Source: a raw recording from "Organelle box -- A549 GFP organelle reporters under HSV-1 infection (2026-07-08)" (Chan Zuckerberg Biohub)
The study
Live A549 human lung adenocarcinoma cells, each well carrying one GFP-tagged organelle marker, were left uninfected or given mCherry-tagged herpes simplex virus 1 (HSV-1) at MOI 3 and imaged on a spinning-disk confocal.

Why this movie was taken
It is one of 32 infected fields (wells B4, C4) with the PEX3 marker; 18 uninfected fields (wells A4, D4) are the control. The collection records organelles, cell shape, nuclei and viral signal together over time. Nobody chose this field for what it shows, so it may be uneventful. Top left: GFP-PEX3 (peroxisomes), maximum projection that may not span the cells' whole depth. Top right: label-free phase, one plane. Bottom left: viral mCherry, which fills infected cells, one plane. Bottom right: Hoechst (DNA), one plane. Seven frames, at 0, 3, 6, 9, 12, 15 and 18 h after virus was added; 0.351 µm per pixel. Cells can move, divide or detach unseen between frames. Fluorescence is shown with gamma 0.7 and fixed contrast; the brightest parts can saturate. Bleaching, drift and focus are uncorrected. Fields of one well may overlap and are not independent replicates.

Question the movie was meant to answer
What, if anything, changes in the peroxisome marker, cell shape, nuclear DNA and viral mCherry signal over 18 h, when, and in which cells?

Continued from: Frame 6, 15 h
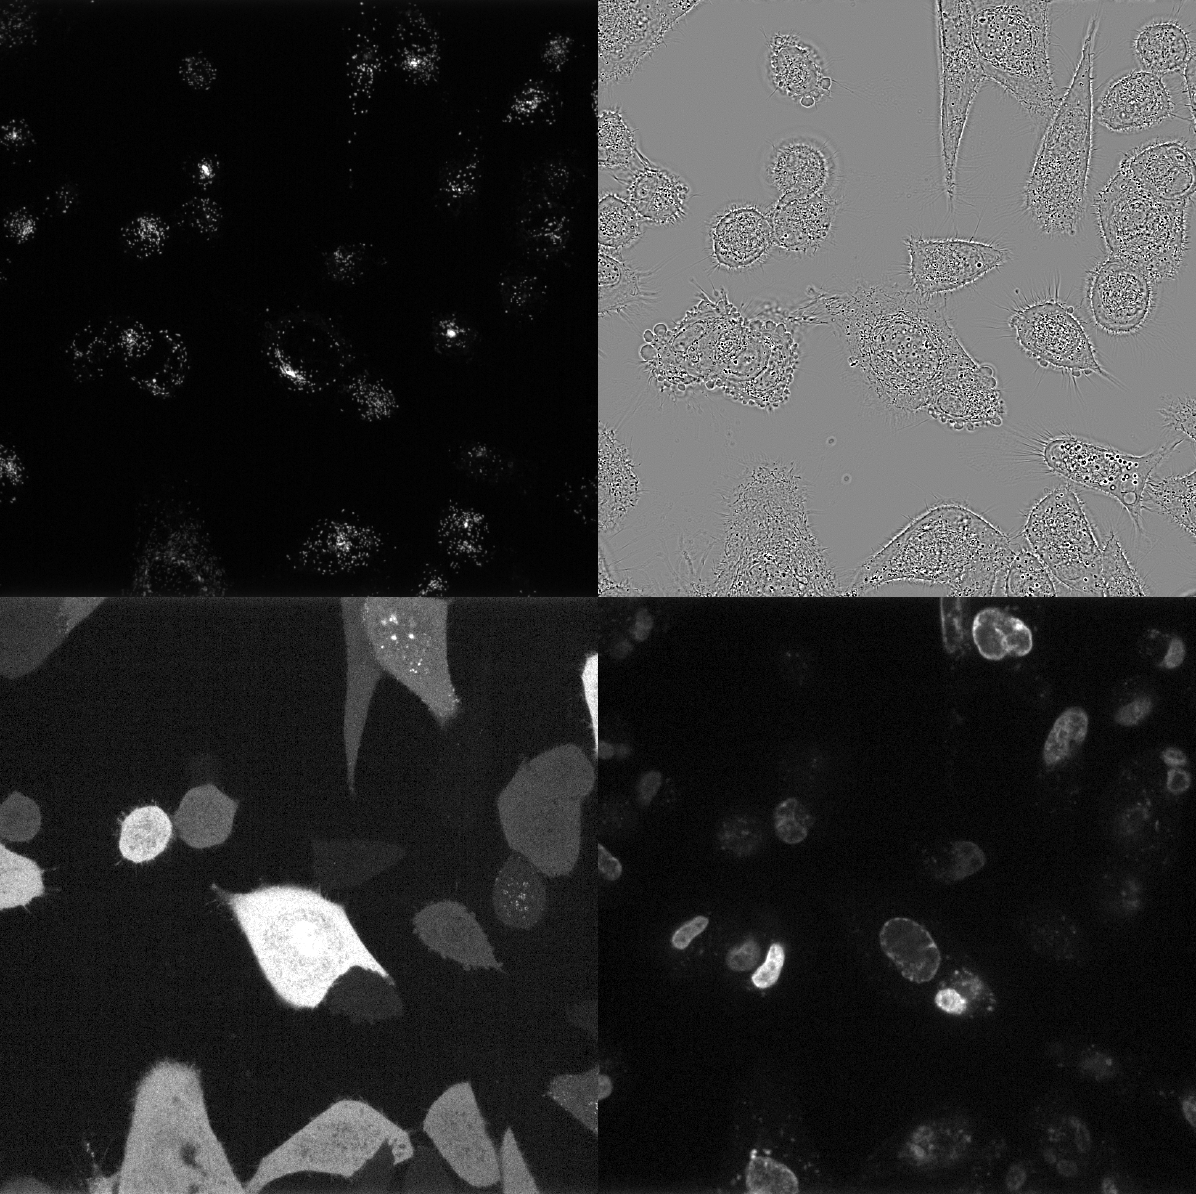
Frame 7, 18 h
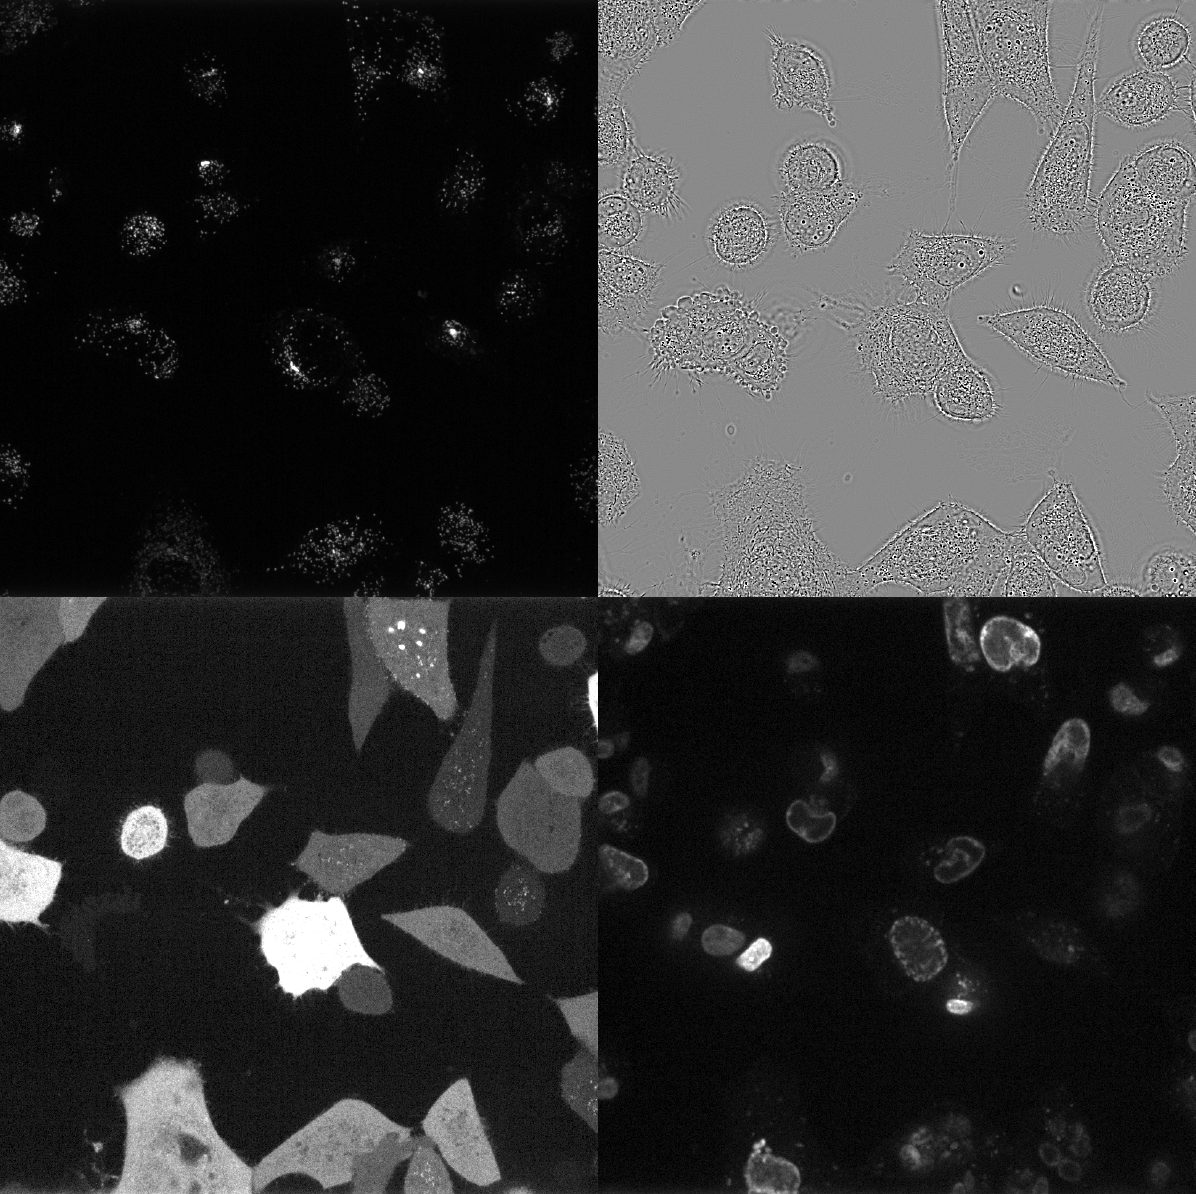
HSV-1 expression has now reached about three-quarters of the cells, and chromatin remodelling has spread with it. The elongated cell, barely above background at 15 h, now has diffuse signal and puncta, and its nucleus has a bright rim. Nuclei of the angular cell above the central cell and of the angular partner touching a rounded cell also have sharp rims and dark interiors, consistent with replication compartments displacing host DNA. Rims now mark most in-focus nuclei, far more than in uninfected fields. In the saturated central cell, the thin chromatin rim has become beaded, probably marginated chromatin breaking into clumps.

Shape remains separable from infection. The small positive cell has re-spread into a spindle, and a blebbing mCherry-negative cell has elongated. The cell in the central cell's notch is now smooth and brighter, so it still makes reporter, yet its intense nucleus has shrunk further, to about half its 15 h section, and dying remains possible. A vacuolated mCherry-negative cell has disappeared, by detachment or migration. In the blebbing clump one member has faint, patchy mCherry, while the cell with the intense nucleus stays at background.

Peroxisomes stay discrete, and the central crescent and the spindle cell's tight cluster persist. No proliferation is visible. PEX3 per area of cell is about 45% of its 0 h value, against 90–110% in uninfected fields, so peroxisomal marker is probably being lost in this infected population, although rounding may hide some of it.

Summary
HSV-1 enters cells, delivers its genome to the nucleus, expresses its genes and copies its DNA there, so a viral reporter and host chromatin give different readouts of progress. From 0 to 3 h the A549 cells behaved normally: two mitotic cells returned to interphase, gaps narrowed and mCherry stayed at noise. By 6 h many cells had contracted onto retraction fibres, before clear reporter expression, while uninfected fields kept spreading. Open area grew from about 17% at 6 h to nearly 40% at 12 h. mCherry was clear in about five cells at 9 h, spread and strengthened through 12–15 h, and reached about three-quarters of cells by 18 h, consistent with staggered progress through the viral programme. Hoechst rims appeared in up to three mCherry-positive cells at 12 h; by 15 h the central, brightest cell had a swollen nucleus with a dark interior, and most in-focus nuclei were rimmed by 18 h. This fits replication compartments displacing host chromatin. Peroxisomes stayed discrete, but PEX3 signal fell from 6 h to less than half per area of cell. In the central cell they formed a crescent against the enlarged nucleus, which may have pushed them aside.

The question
The movie with its controls answers most of it. Viral expression is clear: absent at 0–3 h, present in some cells at 9 h, in most at 18 h. Nuclear remodelling is well supported at 15 and 18 h in several mCherry-positive cells and rarer in uninfected fields, but viral DNA is unlabelled and one plane misses rounded nuclei. Contraction from 6 h affected cells with or without reporter, and some later re-spread. Three uninfected fields from wells A4 and D4 stayed spread, while two more infected fields, one from well C4, also opened gaps, so it is associated with infection, not imaging alone. Peroxisomes did not proliferate. PEX3 per area of cell fell to about 42–50% of its 0 h value in three infected fields but stayed near 90–110% in the three uninfected ones, so bleaching alone is excluded. Host shutoff, which HSV-1 imposes by cutting mRNA and lowering host transcription [PMC7925104], could reduce new GFP-PEX3; focus, rounding and puncta hidden by the projection may contribute. mCherry-positive cells were not the dimmest.

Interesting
1. Contraction precedes reporter and partly reverses: one angular cell became mCherry-positive, then a spindle by 18 h. Virion proteins, early viral genes or neighbour signals could cause this; imaging alone is unlikely because uninfected fields stay spread. The sequence is fairly certain, the mechanism is not. Compare UV-inactivated virus, with frequent imaging.

2. Early onset does not guarantee the strongest expression. A rounded cell barely detectable at 9 h matched already positive spread cells by 12 h and outshone several by 15 h. Genome dose, cell state, or a rounded cell filling the optical section could explain this. Moderately sure; measure whole-cell mCherry in tracked cells and label incoming genomes.

3. PEX3 dimmed early, before clear mCherry, and mCherry-negative areas were later dimmer than positive ones in all three infected fields. Incoming shutoff protein, cell stress, or better survival of larger cells could explain this. The field-wide fall is fairly certain, the per-cell pattern less so. Track single cells in full-depth stacks, stain endogenous PMP70, and compare virus lacking the shutoff protein.

4. The two most intensely Hoechst-stained nuclei became compact, one shrinking in section from about 240 to 33 µm² between 6 and 18 h. Its cell turned moderately mCherry-positive late; the other stayed negative. High dye loading, DNA damage or death might limit expression. Low confidence, because identities across 3 h gaps are uncertain. Stain for γH2AX, cleaved caspase-3 and viral ICP4, at lower dye dose.

